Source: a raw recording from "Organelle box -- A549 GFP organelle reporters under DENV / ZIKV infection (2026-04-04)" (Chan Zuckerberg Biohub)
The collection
Live A549 human lung adenocarcinoma cells, each well carrying one GFP-tagged organelle marker, were imaged in 3D on a spinning-disk confocal every 6 h, uninfected or exposed to Dengue or Zika virus, so that organelles and cell state can be compared between conditions. For this marker there is one well per condition (8 or 9 fields each); fields of a well may overlap and are not independent replicates.

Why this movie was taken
It is one field of the Zika well (A6), not chosen for what it shows. Left, grey: GFP-tagged PNPLA2, a lipid droplet marker, as a maximum projection that may not span the full cell depth (gamma 0.7, fixed contrast, brightest parts can saturate). Right, grey: label-free phase, one plane. There are five frames, at 0, 6, 12, 18 and 24 h after the first; filming began a few hours after virus was added, exact delay and dose not given. Scale 0.352 µm per pixel. No channel reports which cells are infected. Cells can move, divide or detach unseen between frames; bleaching, drift and focus are uncorrected.

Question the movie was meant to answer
In a Zika-exposed well, do the PNPLA2 signal and the shape, number or arrangement of the cells change over 24 h, and if so, how?

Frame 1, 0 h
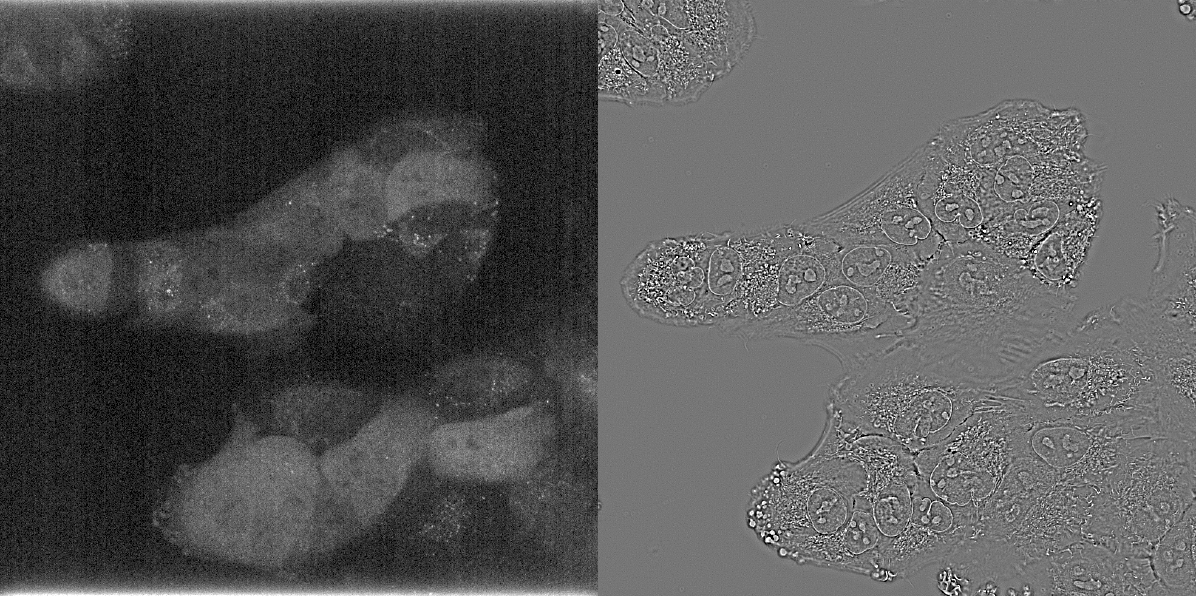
These A549 cells, an epithelial line from lung adenocarcinoma, carry GFP on PNPLA2 (ATGL), the lipase that makes the first cut in stored triglyceride. In other work PNPLA2 moves between cytosol or ER and the droplet surface, where ABHD5 activates it and G0S2 restrains it, so its signal reports where the lipase sits rather than how much fat is stored or how fast it is broken down. Zika virus replicates on remodelled ER, the membrane from which droplets bud, and flaviviruses are known to draw on droplet lipid; the film asks whether that disturbs the lipase or the cells.

At this point most of the lipase appears diffuse, filling cytoplasm and nuclear regions alike, with nucleoli darker in some cells. Its level differs strongly between neighbours, probably through uneven expression. Small puncta, probably droplets, stand out in a sizeable minority of cells in all the islands, near nuclei or cell margins. They are clearest in dim cells, but cells of middling level at the tip of the upper island carry them too.

The cells look healthy in phase: they lie spread in cohesive islands beside open substrate, with smooth oval nuclei, distinct nucleoli and granular cytoplasm. The free edge of the lower island carries a cluster of round vesicles or blebs, probably local edge retraction; uninfected fields show similar edges at this time. Nothing here identifies infected cells, and virus was already present, so this is not an uninfected baseline.

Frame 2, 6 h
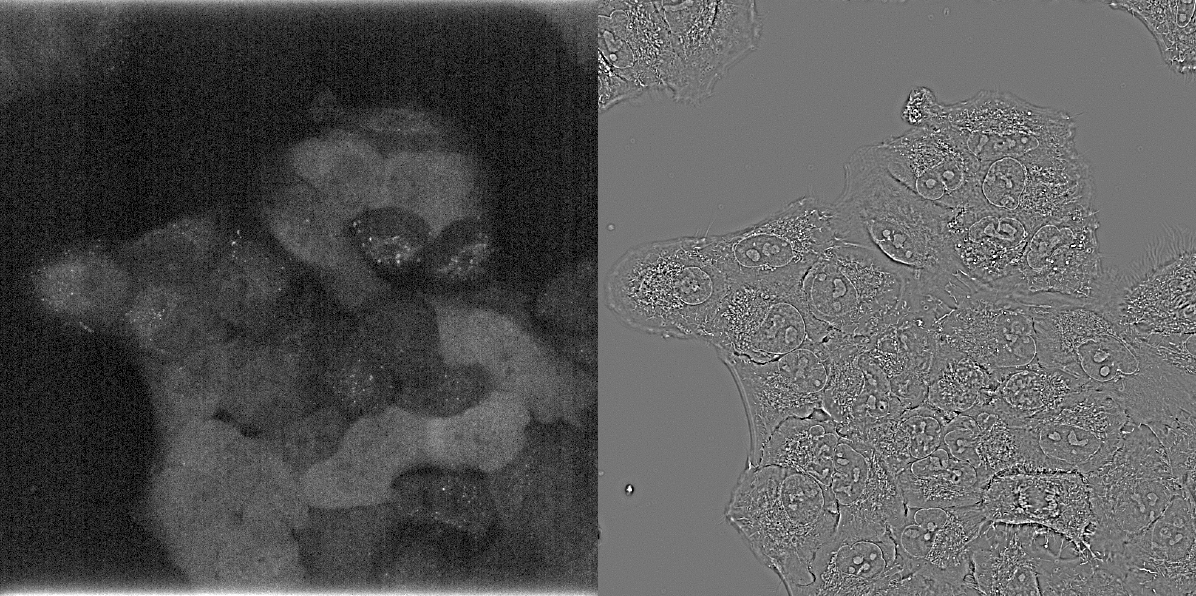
The epithelial cells are growing and reorganising rather than failing. The islands have knitted into a broader, more tightly packed sheet, with cells now covering about two thirds of the field against a little over half before, and many nuclei fill the thinly spread region that joined the two groups. Migration, including from outside the field, and division both contribute. One cell low in the sheet is in anaphase: its edges are sharply drawn in and two parallel sets of chromosomes stand about 12 µm apart with clear cytoplasm between them. It holds PNPLA2 puncta as it divides, so droplet-bound lipase is probably being shared between daughters. The blebbed edge is now smooth, so that stress was either temporary or its cell has moved away.

PNPLA2 remains mostly diffuse, with strong differences between neighbours. In two dim adjacent cells of the upper group, probably punctate ones seen earlier, it forms clearer clusters beside the nuclei, probably on droplets. Low diffuse signal may simply make droplet-bound lipase easier to see; more droplets or greater recruitment would look similar. Scattered puncta also persist in several other cells, mostly of low or middling level, and nothing marks infection, so the pattern cannot be assigned to Zika.

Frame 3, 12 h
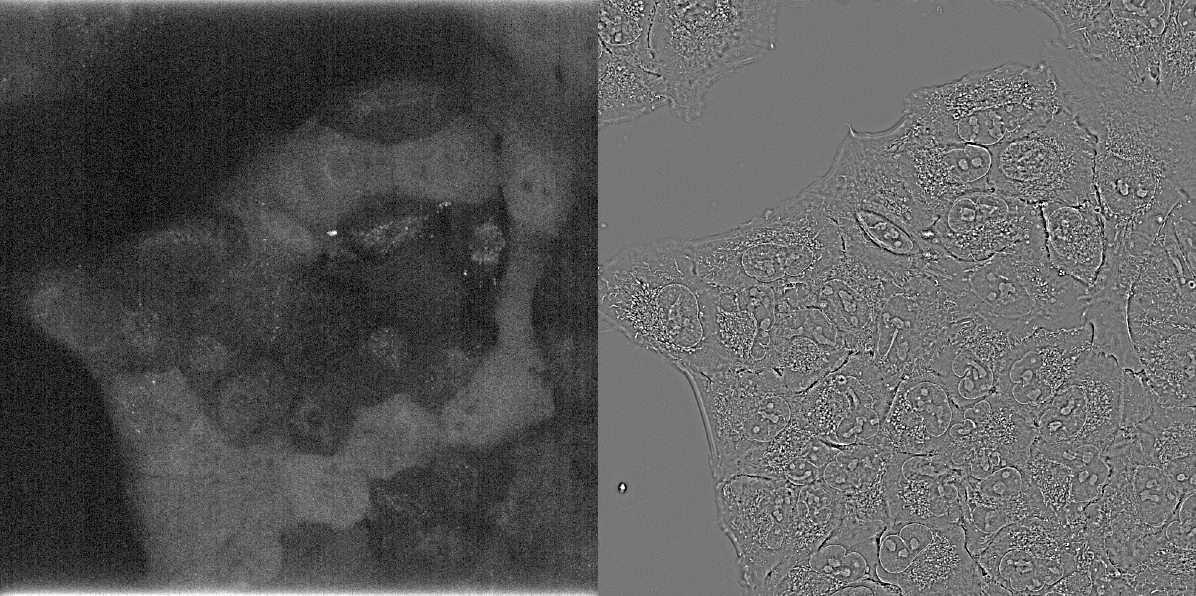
The epithelium keeps spreading and closing its gaps, now covering more than three quarters of the field, with no visible sign of virus-induced damage. Cells along the right side, which faced open substrate at 6 h, now meet the upper group, and the lower-left margin has pushed outward. A newly visible cell with high diffuse PNPLA2 lies beside the upper group, and a narrow PNPLA2-rich strip extends from it toward the lower group, so migration probably explains part of the gap closure. The anaphase figure is gone, consistent with completed mitosis, though daughters cannot be traced. One nucleus beside the upper group is narrow and sharply outlined, perhaps from crowding or local stress.

PNPLA2 puncta have thinned out across the sheet: per area of cell layer, fewer than half as many stand out as at 6 h, while the typical diffuse level is unchanged, so bleaching alone is an unlikely cause. Droplets may be shrinking or releasing lipase as the culture fills in, although a focus difference could hide small ones. Uninfected fields also lose puncta by this time, so Zika is not needed to explain it. The two dim cells, probably the same pair, still hold punctate lipase, but their bright clusters have become finer patches near or over the nuclei. A few intense spots lie near cell borders; they may be clustered droplets or debris.

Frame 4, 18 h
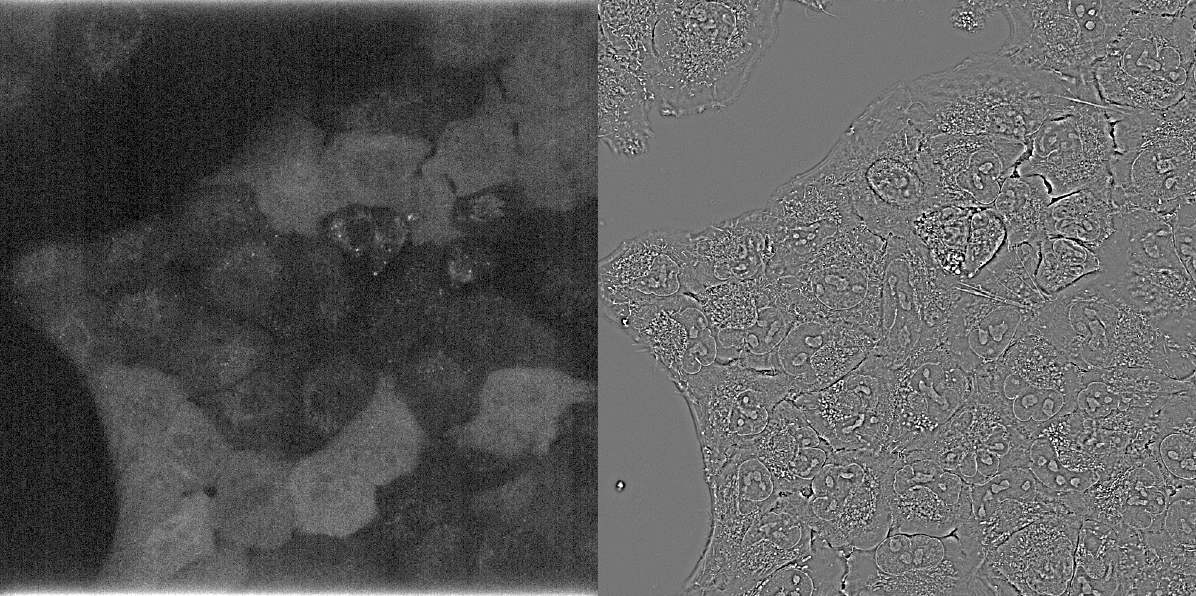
The sheet is still filling in and rearranging, and the dim, punctate cells are probably multiplying. Where one dim cell lay in the upper group, two small, compact cells now press together with sharp borders, their PNPLA2 puncta surrounding dark nuclei. Where its neighbour lay, there are two small cells, each with a perinuclear patch. Recent divisions would explain this, with daughters inheriting droplets and low expression. Shrinkage or neighbours moving in is possible, as neither of these divisions was caught. The stronger puncta in the compact pair may reflect crowding of droplets into less cytoplasm rather than new lipase recruitment.

The PNPLA2-rich strip has gone and the cells at its ends are now separate, so that bridge probably retracted. Dark clefts divide several upper cells, suggesting locally loosened contacts or pulling. The narrow nucleus noted earlier, if the same one, is now oval, which favours temporary deformation over death. Elsewhere PNPLA2 remains diffuse and the cells stay spread, with no sheet-wide response attributable to Zika.

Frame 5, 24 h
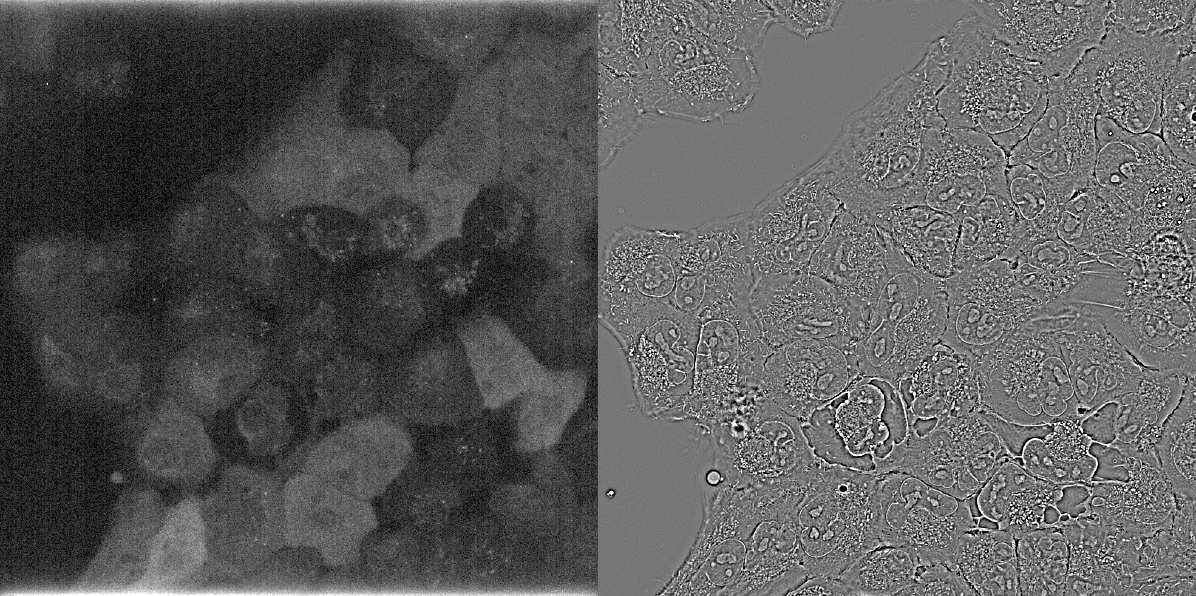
The sheet now shows its first clear local damage. In its lower part, several cells are bordered by smooth, scalloped clear spaces. One has drawn into a compact body inside a ring about 35 µm across that is almost empty of PNPLA2, leaving a faint lipase rim around its nucleus. The ring's cusped outer edge would suit a gap left by lost adhesion. Beside the cells further along, however, the spaces are closed, round-walled compartments split by thin partitions, with no obvious retraction fibres, which fits large vacuoles at least as well. In other cell types Zika swells the ER into such vacuoles before a paraptosis-like death (PMC6971992, PMC9555206), and in infected A549 cells rounding begins about a day after infection (PMC9431523). Blebs and a detached sphere holding GFP at the left margin suggest a nearby cell is shedding fragments or dying; the margin has pulled in there. At the right edge another cell has become rounded and coarsely granular.

Elsewhere the epithelium remains spread. The upper clefts have largely closed and the compact pair has flattened, so those contacts recovered. Four dim cells there still hold perinuclear puncta, fitting inherited low expression and droplets better than passing recruitment. Most other cells keep diffuse lipase.

Over 24 h, then, PNPLA2 shows no redistribution specific to the virus: puncta became sparser, as they also do in uninfected fields. The late, patchy damage could be viral injury, but crowding, mechanical tension or imaging stress remain possible without an infection marker.

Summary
PNPLA2 cuts stored triglyceride when it reaches lipid droplets, so its GFP signal shows where the lipase sits, not lipolysis rate. At 0 h most A549 cells hold it diffusely, at very unequal levels, and a sizeable minority, clearest among dim cells, carry puncta, probably on droplets. The islands merge into a broader, more crowded sheet by 6 h and close further gaps at 12 h, through migration and division; one cell is in anaphase at 6 h, though its daughters are not traced. Puncta thin out between 6 and 12 h and stay sparse. Two dim cells in the upper group show clear perinuclear lipase clusters at 6 h and finer patches at 12 h. Four smaller punctate cells occupy that area at 18 h and four dim punctate cells remain at 24 h, fitting inheritance of droplets and low expression. Clefts between upper cells at 18 h have largely closed by 24 h, so contacts there can recover. Only at 24 h do smooth clear spaces, gaps or large vacuoles, surround several lower cells, with debris and a GFP-containing sphere near the left margin.

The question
Partly answered. The cells change clearly: separate islands covering a little over half the field (0 h) become a crowded sheet covering almost nine tenths (24 h), when several lower cells become compact or bordered by clear spaces. The three uninfected fields checked fill in similarly, so that growth is not a Zika effect. PNPLA2 puncta per area of cell layer fall to well under half, mainly between 6 and 12 h, then persist best in a small group of dim cells. They also fall in the uninfected fields, so this is probably culture- or imaging-related. The typical diffuse level stays steady, so there is no general loss of lipase signal. The clear spaces are the best candidate for a viral effect: none of the three uninfected fields shows them at 24 h, while two other fields of this Zika well each contain a cell ringed by vacuole-like compartments. With one well per condition and no infection marker, cause is not established, and a lipase response confined to infected cells cannot be excluded.

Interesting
1. Clear spaces, 24 h. These may be retraction gaps or large vacuoles, which other work links to Zika-induced, paraptosis-like death (PMC6971992). Closed compartments with thin partitions favour vacuoles in some cells; the cusped ring around one cell could be a gap. Membrane dye, viral-antigen staining and faster filming, beside uninfected wells, would separate these.

2. Puncta in dim cells, 6–24 h. Lineages may differ heritably in droplet load, or low diffuse lipase may simply unmask droplet-bound enzyme. I am fairly confident of the pattern, less of the lineage. Neutral-lipid staining with lineage tracking would test both; comparing droplet content with GFP level would test unmasking. The wider loss of puncta as the sheet fills may mean droplets are used up during growth; neutral-lipid staining over time would show it.

3. Diffuse signal in nuclei, with darker nucleoli in some cells (0 and 12 h). The intact fusion, about 80 kDa, should enter nuclei slowly by diffusion, so this may be clipped GFP, active import or entry during mitosis. Projection could add cytoplasmic signal, so confidence is moderate. Single optical sections, an anti-GFP blot and fractionation would help.

